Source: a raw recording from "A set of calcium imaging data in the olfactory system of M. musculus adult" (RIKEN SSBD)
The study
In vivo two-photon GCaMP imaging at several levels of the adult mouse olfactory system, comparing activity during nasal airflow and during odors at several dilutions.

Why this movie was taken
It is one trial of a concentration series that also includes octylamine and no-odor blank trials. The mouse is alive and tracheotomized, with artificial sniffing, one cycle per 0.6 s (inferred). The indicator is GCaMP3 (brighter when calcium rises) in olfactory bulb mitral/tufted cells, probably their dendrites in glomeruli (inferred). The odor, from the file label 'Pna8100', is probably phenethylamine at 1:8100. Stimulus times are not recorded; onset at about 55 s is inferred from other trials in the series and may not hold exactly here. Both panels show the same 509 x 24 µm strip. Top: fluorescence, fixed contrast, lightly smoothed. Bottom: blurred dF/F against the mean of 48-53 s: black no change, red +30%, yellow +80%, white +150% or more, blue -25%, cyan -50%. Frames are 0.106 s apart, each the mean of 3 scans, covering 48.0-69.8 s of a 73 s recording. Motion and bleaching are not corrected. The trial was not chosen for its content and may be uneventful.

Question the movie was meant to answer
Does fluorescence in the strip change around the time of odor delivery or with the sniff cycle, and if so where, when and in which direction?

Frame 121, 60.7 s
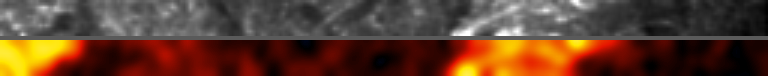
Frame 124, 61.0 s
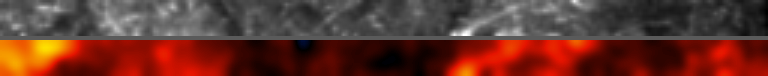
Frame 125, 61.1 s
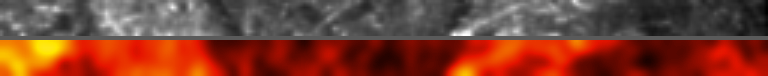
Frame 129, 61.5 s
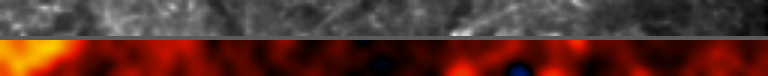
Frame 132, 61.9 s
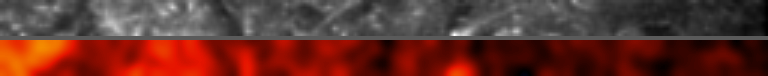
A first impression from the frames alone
Late excitation of weakly responding tissue starts before the odor-driven glomeruli fail. Seen: the cluster jumps at 61.0 s and peaks near 43% at 61.2 s. At that time the second responder is still at or near its maximum (about 75% at 61.3 s), and the first has only reached an ordinary plateau trough before a last small crest. Inference: if odor offset simply removed lateral inhibition driven by these two glomeruli, their activity should fall first. The order instead suggests direct sensory input at valve switching, release from an inhibitor outside the strip, or a presynaptic change. Indicator lag is shared by all territories, so it does not easily explain the order. The earlier notes list release from inhibition but do not use this timing against it.

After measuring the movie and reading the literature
Quiet tissue flares in one post-odor sniff
About six seconds after an odor response begins in a mouse's olfactory bulb, a stretch of quiet tissue flares within a single sniff in all four odor trials examined, but in this trial one of the two strongly driven patches is already weakening in that same sniff, so the flare cannot be said to come first.

Three needed tests could not be run: no valve or flow trace, no unaveraged scans, and no repeat of the same condition. Odor offset is therefore inferred.

The strip holds several territories of mitral/tufted dendrites. In this trial the first responder (D) switches on at about 55.1 s and adapts; the second (A) climbs slowly. At 61.04 s the far tissue (E), the cluster (B) and the broad stretch (C) brighten. This is real: in that sniff B rises 56 points against 16-25 in the five before, C 38 against 10-17, and E 44 against 1-6. Halves agree, and there is no in-plane jump.

The proposed order is half right. A keeps its full sniff response and weakens only at about 61.7 s. D does not: its rise in the same sniff drops to 17 from 34-50, and its three-frame sum lies below every control window. No single frame of D is clearly significant before 61.78 s, and its first upstroke is near normal, so a lead of one or two frames remains possible. It is not shown, because lost drive is invisible between inhalations.

E's flare repeats in 4 of 4 odor trials, 5.94-6.04 s after D's first steep rise, moving with the late-starting trial, and 0.19-0.25 s before the predicted sniff peak. The B increase does not generalise: it is in the two 1:8100 trials only, 2 of 4. D weakens in those two but strengthens in Oca300 and Oca100. These are at least two phenomena, and I claim repetition only for E.

In the one blank, E's two largest rises fall at 55.0 and 61.0 s, suggesting that air switching reaches it. About half of sensory glomeruli are reported to respond to airflow. But the flare exceeds the blank's, and E is silent at odor onset in 4 of 4 trials. Switching alone is not enough.

My best account (about 55%) is switch-related input in the first post-odor inhalation, with odor gating its size. Lateral release remains plausible for B and C: B is suppressed early in 4 of 4 trials and C in 3 of 4. For E it is weaker: no clear early suppression in any trial, later suppression only in Oca8100. Sensory-level release cannot be separated.

Offset responses are known; the nearest paper opened reports OFF glomerular regions. What is left is their sniff timing and the comparison with driven neighbours. The probable source paper was not available and may show these traces.

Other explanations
(a) Release from lateral inhibition driven by glomeruli in the strip: about 20% as main cause overall; more for B and C, less for E.
For: over the first 0.6 s of odor, B is suppressed in 4 of 4 trials (-14, -21, -19, -11%; baseline cycle SD about 3) and C in 3 of 4 (-7, -5, -9%). D loses drive in the flare sniff in the 2 trials where B and C grow.
Against: E is not suppressed early in any of 4 trials beyond about 1.2 SD, and stands at +14, -2, -11 and +8% just before its flare, so only Oca8100 shows later suppression. In Oca300 and Oca100 E flares while D strengthens and A is still near plateau.
The timing argument does not exclude this rival.

(b) Receptor- or axon-level release (odor suppresses or antagonises air-driven sensory input): about 15%. It fits the excess over blank; mitral/tufted calcium alone cannot separate it.

(c) Release from an inhibitor outside the 24-um strip: about 7%, untestable here.

(d) Motion, light or processing artefact: about 3%. No in-plane jump, no clipping to black in E and under 0.4% saturation at the event, repeats in 4 of 4. Axial motion is unmeasured. E is dim, so percentages are sensitive to offset. The gap beside E (x 625-685) also rises in 3 of 4 (26, 22, 22 v 2-13) and not in Oca100, so E may not be one isolated glomerulus.

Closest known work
Nearest: PMC3578271 (passages opened): OFF calcium responses in mouse juxtaglomerular neurons, 2% of 91 responding glomerular regions OFF, latency following odor duration. Same: offset transients in glomeruli. Left as new: the sniff timing, recurrence across two odors, and the comparison with driven territories in one strip.
PMC4219419 (opened): occasional mitral off-responses, none in almost 1000 external tufted cell-odor pairs. Somata; no glomerular ordering.
PMC3610170 (opened): offset responses produced by sniff bursts in awake mice; fixed artificial sniffing here makes that unlikely.
PMC6397952 (opened): some M/T cells signal concentration decrements.
PMC8059884 (opened): M/T suppression is nearly always matched by suppressed glutamate input, favouring presynaptic release.
PMC13116878 (opened): airflow responses in about 50% of sensory glomeruli and mitral dendrites in 80%, citing earlier work.
PMC7335155 (opened) and PMC5719977 (opened): antagonism and odor history; no offset ordering in the passages read.

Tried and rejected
- Single-frame decay-corrected timing of D's loss: too insensitive between inhalations; replaced by sniff rises and multi-frame sums.
- Residual with extrapolated trend biased by adaptation; not used for order.
- Long control windows in Oca300 and Oca100 inflated SD; shortened in a check.
- Sniff reset: B peaks at 61.25 s against 61.28 s predicted, so not reset.
- A weak B increase in Oca300, suggested by a check (z 3.0, 4.1), failed the sniff-rise test (36 v 33-54) and is dropped.
- Could the excerpting make it? Three-scan averaging blurs order by up to about 0.1 s and light smoothing mixes neighbouring pixels, but neither makes a one-sniff flare. Linearising assumes gamma 0.8 and zero offset, so percentages are approximate. The dF/F panel's blur was avoided by measuring the gray panel. Only 48-69.8 s of 73 s is available.

